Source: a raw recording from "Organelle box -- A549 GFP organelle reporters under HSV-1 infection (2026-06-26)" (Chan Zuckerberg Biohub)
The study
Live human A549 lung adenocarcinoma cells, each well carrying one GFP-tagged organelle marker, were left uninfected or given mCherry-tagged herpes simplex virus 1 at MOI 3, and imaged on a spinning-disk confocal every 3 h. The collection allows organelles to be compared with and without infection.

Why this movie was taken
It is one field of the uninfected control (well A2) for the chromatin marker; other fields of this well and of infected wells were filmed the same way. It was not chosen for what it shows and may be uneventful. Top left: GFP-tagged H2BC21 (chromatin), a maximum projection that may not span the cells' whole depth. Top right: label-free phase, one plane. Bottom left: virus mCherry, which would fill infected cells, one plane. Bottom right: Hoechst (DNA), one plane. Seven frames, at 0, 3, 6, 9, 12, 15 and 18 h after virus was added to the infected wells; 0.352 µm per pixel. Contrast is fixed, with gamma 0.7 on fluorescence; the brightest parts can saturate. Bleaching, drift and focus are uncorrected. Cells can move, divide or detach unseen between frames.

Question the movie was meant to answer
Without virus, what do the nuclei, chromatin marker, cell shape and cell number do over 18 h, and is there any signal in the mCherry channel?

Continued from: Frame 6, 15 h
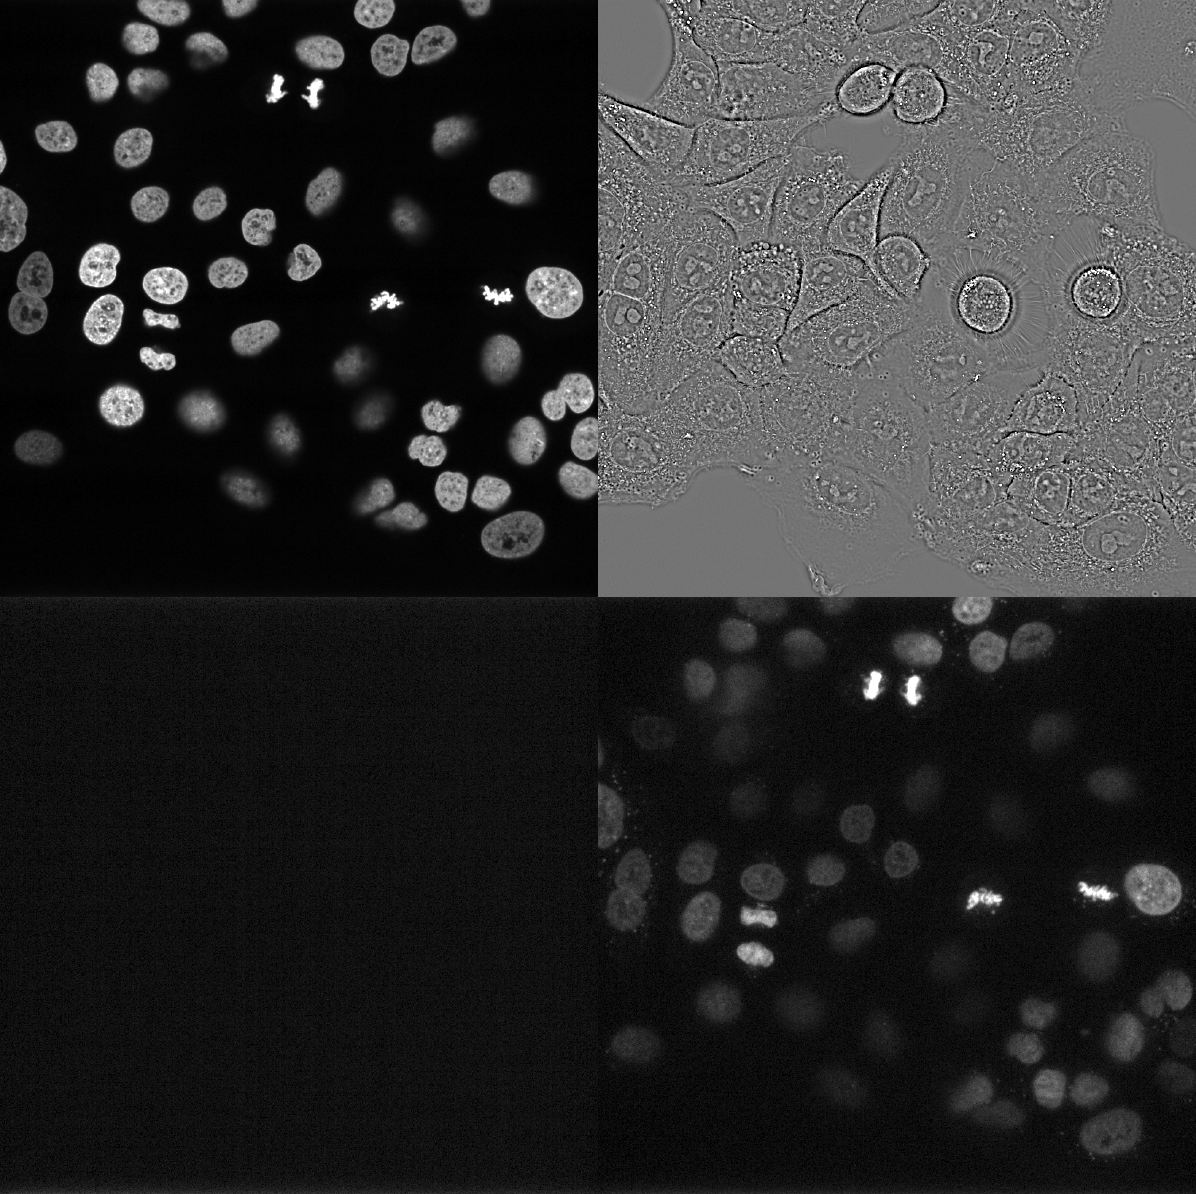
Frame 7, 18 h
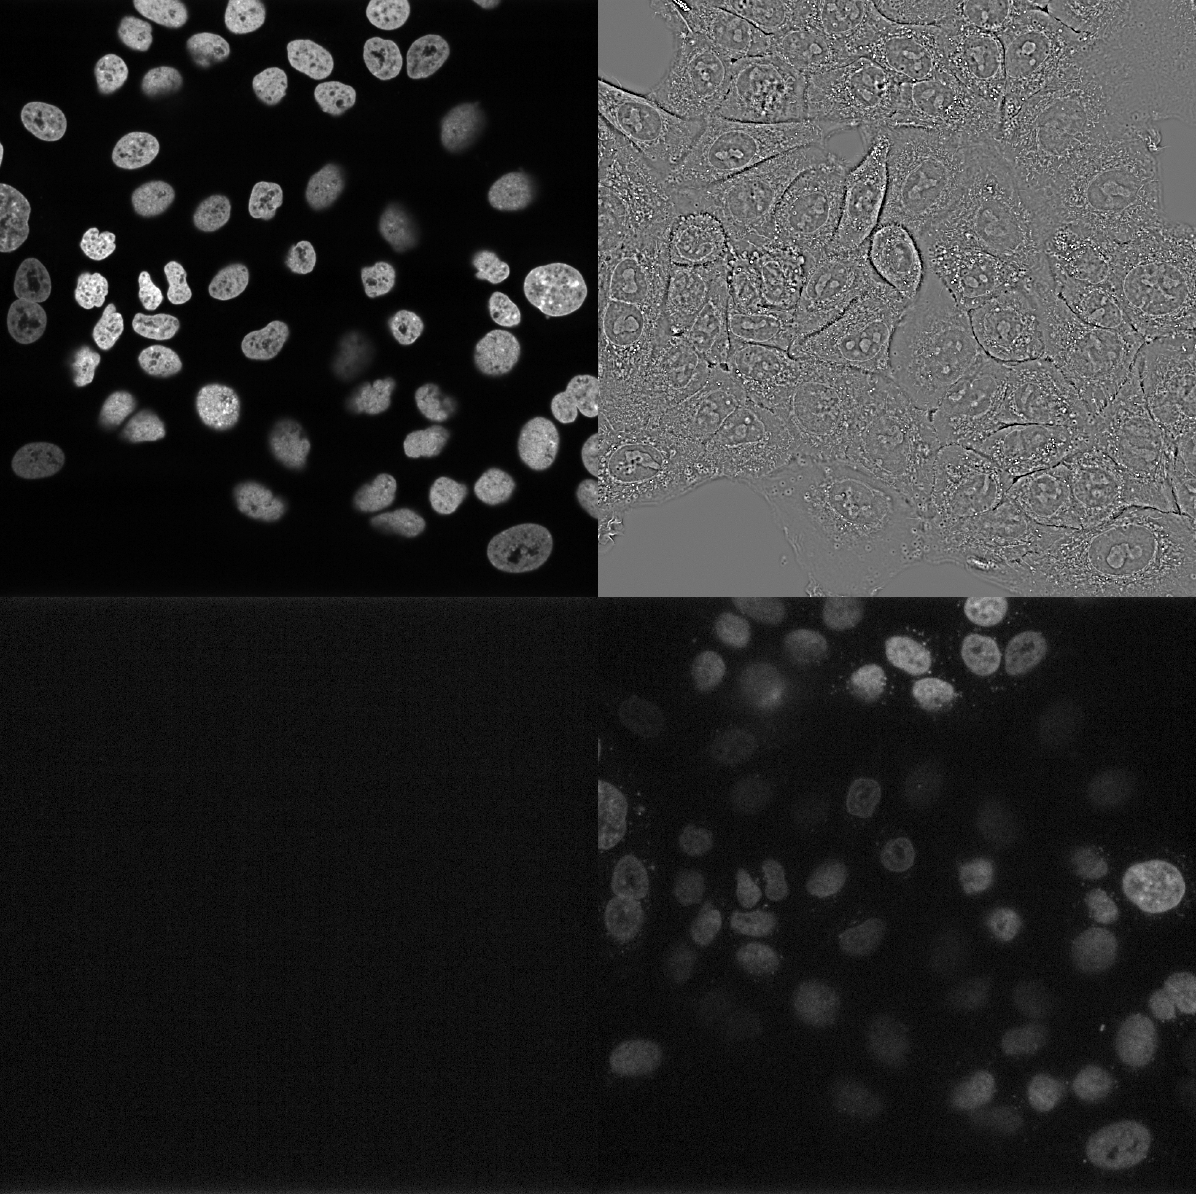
Every mitosis caught at 15 h has finished, and no condensed plate is evident in the H2BC21 signal. Division has not clearly subsided, however, because about four further nuclei entered and left mitosis between frames. Both metaphase cells have become pairs of small interphase-like nuclei. The late-anaphase daughters beside the upper gap have flattened and look like interphase nuclei again.

Three bright nuclei in the left-central group, still in interphase at 15 h, have each been replaced by two small, crinkled ones, so mitosis fits within three hours in each. A fourth new pair has replaced one of the two nuclei below them. Its position points to the granular nucleus as parent, but its faint Hoechst fits the dimmer neighbour better, so whether granular chromatin led into mitosis there is unresolved. These divisions lift the count from about 57 to 62, against about 37 at the start.

The large bright nucleus remains undivided, and the old pair beside the gap is still irregular after nine hours. Migration and respreading have nearly closed the upper gap. No clear death is evident, and mCherry remains at background.

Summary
These uninfected A549 cells cycle as an adherent epithelial population: they flatten and migrate in interphase, round up to divide, then respread. Tagged H2BC21 follows this because histones stay in the nucleosomes as chromatin condenses, segregates and decondenses.

From 0 to 3 h the cells spread without visible mitosis, and nuclear outlines shifted with migration. At 6 h one nucleus had condensed as in prophase, and a small pair at the field edge had probably just divided. At 9 h the field held a metaphase cell, a late-anaphase or telophase pair and several crinkled pairs, probably new daughters. Divisions continued at 12 and 15 h, when two rounded cells carried chromosome plates and another was separating its chromosomes. By 18 h these had become flattened interphase daughters, so segregation, cytokinesis and much of nuclear re-expansion fit within 3 h.

Counting nuclei cut by the field edge, there were about 37 at 0 h, 38 at 6 h, 45 at 9 h, 51 at 12 h, 57 at 15 h and 62 at 18 h, a rise of roughly 70%. Division and respreading nearly closed the upper gap.

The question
The movie answers most of this clearly for one field. Without virus, interphase nuclei keep textured H2BC21 with nucleolar holes, and strong condensation appears in mitosis (6, 9, 12 and 15 h). Notched, lobed and crinkled nuclei also arise here, so irregular shape alone cannot indicate infection. Cells alternate between flat and rounded forms, and nuclear number rises by about 70%, mainly through division. No clear death is seen, though unseen detachment and movement across the field edge limit the count. mCherry stays at background in every frame, as in three other uninfected fields, whereas an infected field brightens from 6 h, so the channel would have shown infection. Chromatin intensity is answered only partly: total nuclear Hoechst falls by about 45%, which points to dye loss, bleaching or focus, while total H2BC21 rises by about a third, consistent with new tagged histone being made. Saturation, focus and uncertain lineages across 3 h gaps limit both readings.

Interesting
1. Net growth is delayed, then fast, and not only in this field. Here the count barely changes to 6 h and then climbs. Adding three other fields of the well, nuclei rise by about 3% from 0 to 6 h and by about 42% from 6 to 18 h, although a few early divisions do occur in those fields. A delay after handling or medium change, Hoechst exposure (known to slow proliferation at some doses, PMC11468280) or partial synchrony from plating could explain it. Confidence in the timing is good for this well, but the fields may overlap and the cause is unknown. Imaging every 10 minutes with a FUCCI reporter, in several wells with and without Hoechst, would separate these.

2. The nucleus that was small and pointed at 0 h appears to become the large bright one in the right-hand cluster, growing in projected area from about 116 to 359 µm² and still undivided at 18 h, while its neighbour roughly doubled in area and divided. Its summed H2BC21 about doubled by 12 h, and its Hoechst held steady while the field's fell, which fits DNA replication but could also come from flattening into focus. A long S/G2 phase or endoreplication remain possible. Growth is clear, its cause is not. Volume imaging, DNA-content measurement and EdU would separate them.

3. Hoechst puncta surround some nuclei in every frame, most clearly near the upper and left edges, nearly all without matching H2BC21; one doublet at upper left has faint H2BC21 and may be chromatin debris. The rest could be mitochondrial DNA, dye in lysosomes or mycoplasma, which host DNA fragments can mimic (PMC12270630). The puncta are clear, their identity is unknown. Mitochondrial and lysosomal co-stains, DNase treatment of fixed cells and mycoplasma PCR would help.

